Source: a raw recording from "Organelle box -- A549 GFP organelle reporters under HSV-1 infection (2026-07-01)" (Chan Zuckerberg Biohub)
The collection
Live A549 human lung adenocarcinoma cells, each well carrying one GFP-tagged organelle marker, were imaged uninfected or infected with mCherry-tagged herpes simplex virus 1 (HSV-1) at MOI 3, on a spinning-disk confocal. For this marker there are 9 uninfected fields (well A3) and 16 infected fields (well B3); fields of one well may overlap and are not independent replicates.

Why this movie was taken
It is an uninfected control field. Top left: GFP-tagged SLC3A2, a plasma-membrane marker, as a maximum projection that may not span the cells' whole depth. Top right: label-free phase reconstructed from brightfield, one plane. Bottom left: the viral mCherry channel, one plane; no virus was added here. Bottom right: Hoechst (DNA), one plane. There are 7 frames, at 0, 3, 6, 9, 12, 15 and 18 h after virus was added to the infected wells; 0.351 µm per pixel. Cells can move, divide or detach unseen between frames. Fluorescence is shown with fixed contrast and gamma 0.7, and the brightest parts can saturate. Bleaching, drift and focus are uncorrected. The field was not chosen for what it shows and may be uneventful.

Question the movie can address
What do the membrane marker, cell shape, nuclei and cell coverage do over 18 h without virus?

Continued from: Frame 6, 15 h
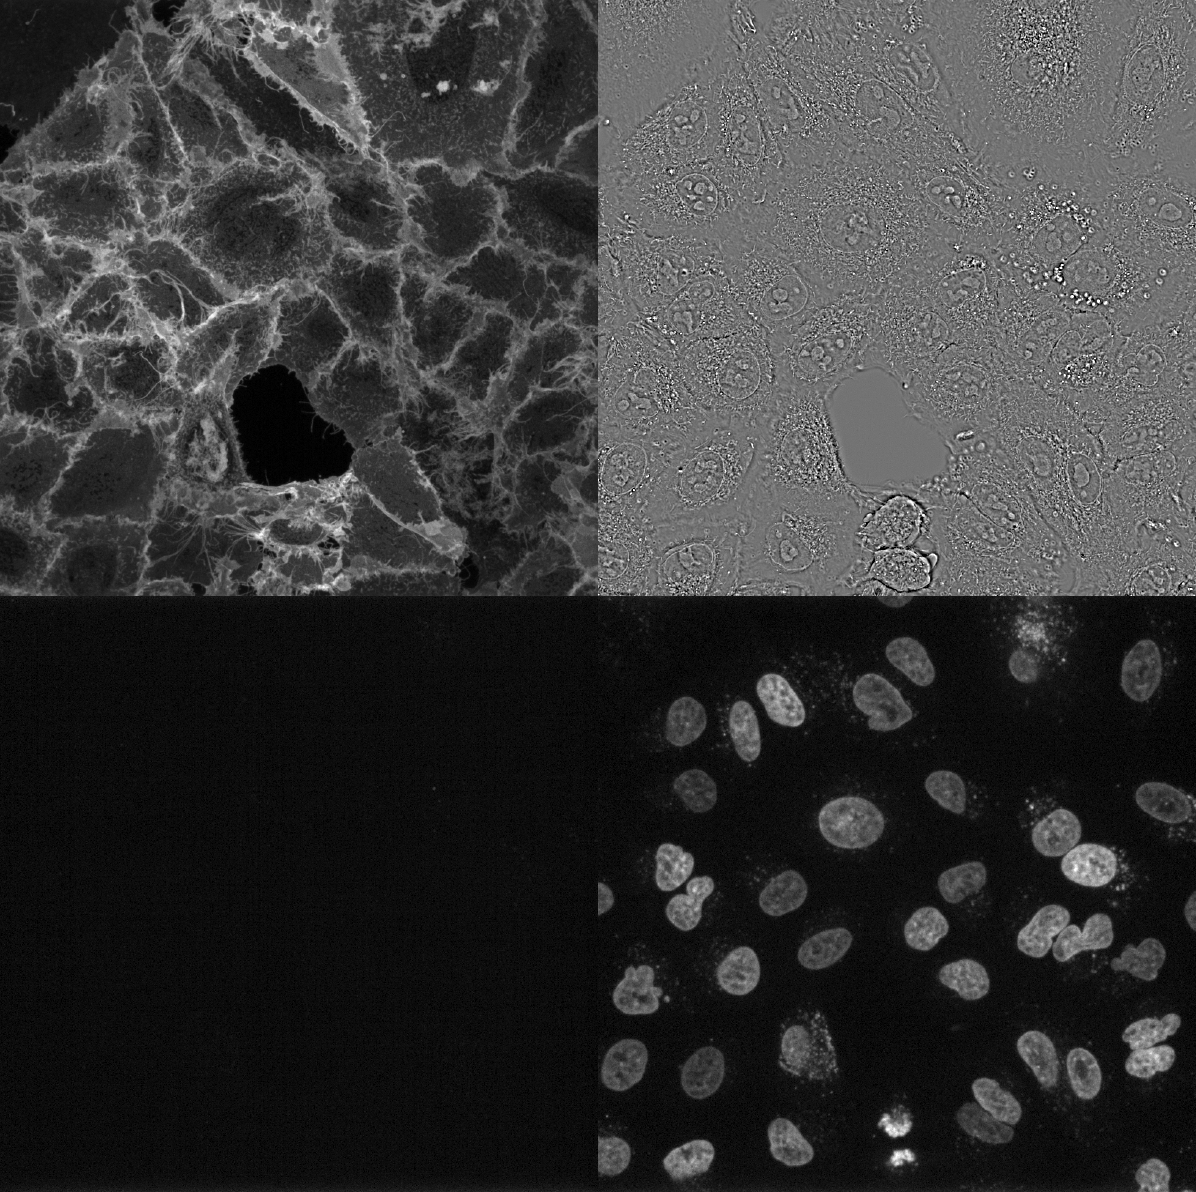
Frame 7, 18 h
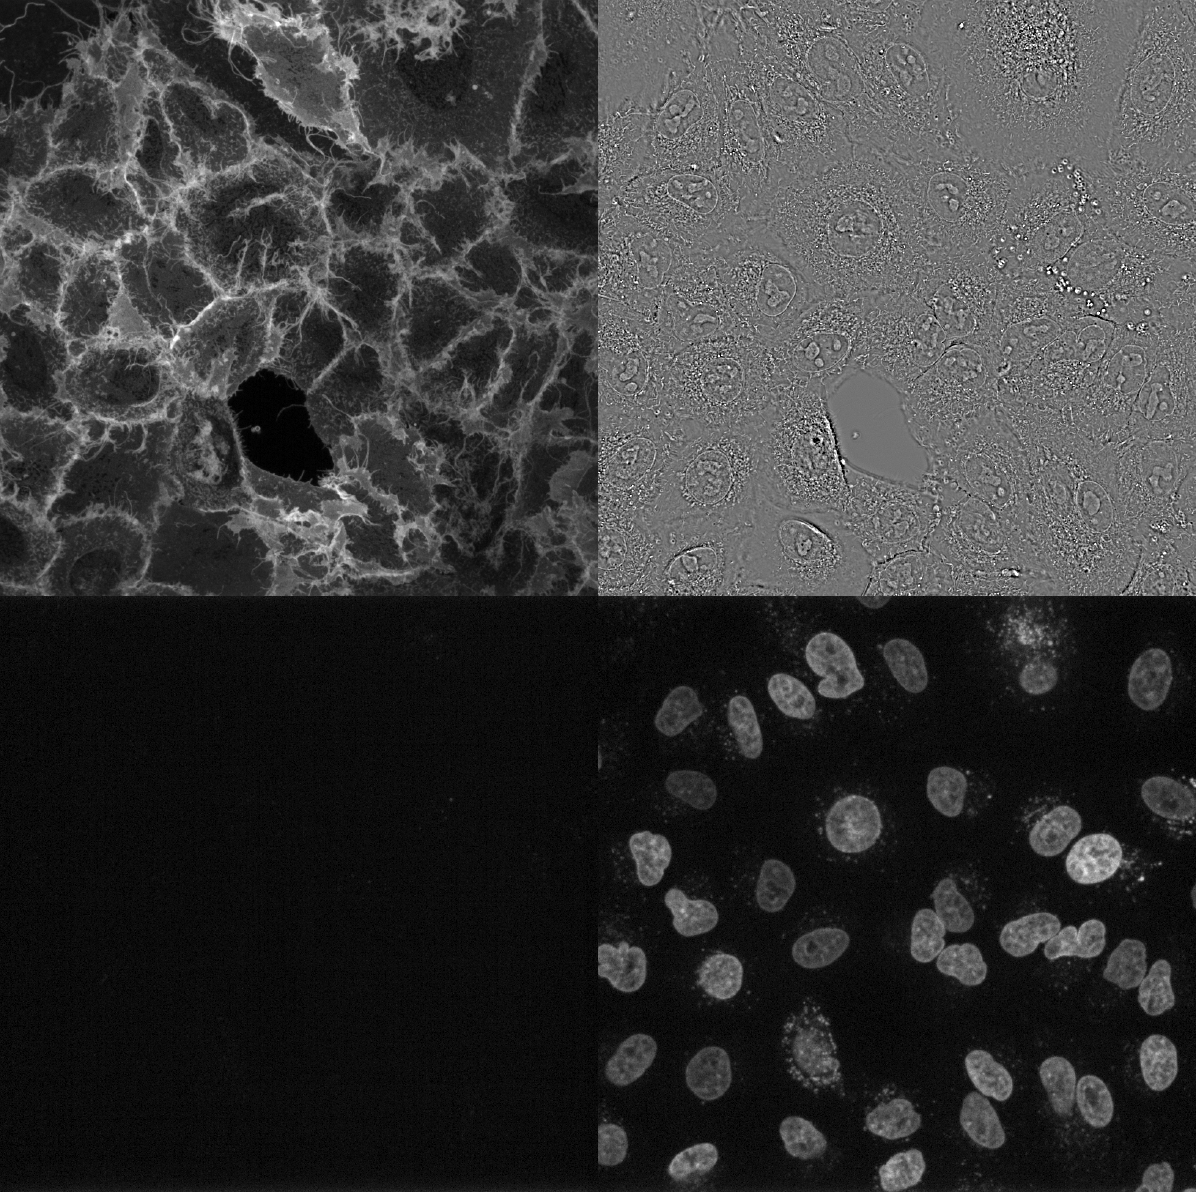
The last visible division has finished and the sheet is settling: no clear mitotic figure remains, though seven snapshots cannot show whether cycling has slowed. The telophase pair below the gap has become two decondensed, mottled nuclei in flattened cells, confirming that call and again fitting exit and respreading within 3 h. At lower right, overlapping daughter nuclei have separated, as expected when daughters spread or migrate apart. Three nuclei right of centre have instead drawn together, probably as their cells rearrange. Lobed nuclei persist.

SLC3A2 remains mainly along borders and protrusions, with new folds over the large central cell, probably renewed dorsal ruffling. The gap has narrowed by over a quarter, chiefly from its right side, but is still open. The cell on its left keeps the internal SLC3A2 patch and Hoechst specks it has had since 0 h; its nucleus is indistinct again, as at 6 and 9 h, so a focus shift is likelier than new stress.

Over 18 h without virus, cells divided, respread and increased coverage, with mCherry still near-empty.

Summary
A549 cells spread, touch and divide as a loose epithelial sheet, and SLC3A2 shows their borders, folds and protrusions. At 0 h large gaps separate flat cells, and two rounded cells are probably in mitosis. By 3 h the one right of centre has become a pair of spread daughters, and neighbours are advancing into the gaps. Many of the bright folds seen at 3 h have gone by 6 h, as expected of transient ruffles. A cell with scattered, clumped chromatin at 6 h yields two interphase nuclei by 9 h, and a blebbed nucleus with rimmed chromatin at 9 h yields two by 12 h. Divisions cluster at 12–15 h, when about six pairs of daughters appear and a telophase pair forms below the gap; that pair has decondensed by 18 h. Cell-free area falls from about 16% of the field to 2%, mostly by 9 h. The central gap shrinks from about 2400 to 800 µm² but stays open. Most area is therefore covered before most divisions, so spreading and migration, probably driven by actin, do much of the filling.

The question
Partly answered. Without virus, SLC3A2 stays mainly at borders and protrusions, with changing folds and occasional internal patches (all frames). Cells round for mitosis and respread (0–3, 6–9, 12–15 and 15–18 h). Nuclei condense, divide and decondense, though many remain lobed. Coverage rises (compare 0, 9 and 18 h), and a second uninfected field fills similarly. Daughters start smaller than their mothers, but about fifteen probable divisions leave nuclei in view little changed (roughly 39 at 0 h, 42 at 18 h), probably because cells also cross the field's edges; general crowding is not shown. mCherry stays near-empty. One nucleus here had rimmed chromatin in a single frame before dividing. In one infected field many nuclei were rimmed or hollow at 9 and 18 h as mCherry rose, and HSV-1 is known to marginalize chromatin (PMC5378911). An irregular or briefly rimmed nucleus therefore cannot by itself indicate infection. One small field at 3 h intervals cannot give division rates or exclude unseen loss or migration. Maximum projection and uncorrected bleaching prevent conclusions about total SLC3A2.

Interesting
1. Nuclear irregularity is not simply inherited. The nucleus with the stalked bleb gave indented or lobed daughters at 12 h, but a second blebbed nucleus gave rounder ones at 15 h, and a smooth oval nucleus left of centre gave lobed ones. Lamina defects or missegregation could contribute. The lineages are likely, the cause unknown. Test with lamin and centromere labels imaged every few minutes.

2. The cell left of the gap keeps an internal SLC3A2 patch and Hoechst specks throughout, without visibly dividing. Its nucleus is indistinct at 6, 9 and 18 h but clearer at 0, 3, 12 and 15 h, so focus seems likelier than progressive damage. Specks could be lysosomal dye or mitochondrial DNA. Confidence is low; test with z-stacks, LAMP1, a mitochondrial marker and a senescence stain.

3. The daughters of the 0 h mitotic cell right of centre carry refractile granules from 3 to 18 h, first in tight clusters and later more dispersed. These could be lipid droplets, lamellar bodies or vacuoles shared out at division. Persistence is fairly clear, identity and inheritance uncertain. Test with a neutral-lipid dye, ABCA3 or electron microscopy, plus faster imaging through mitosis.

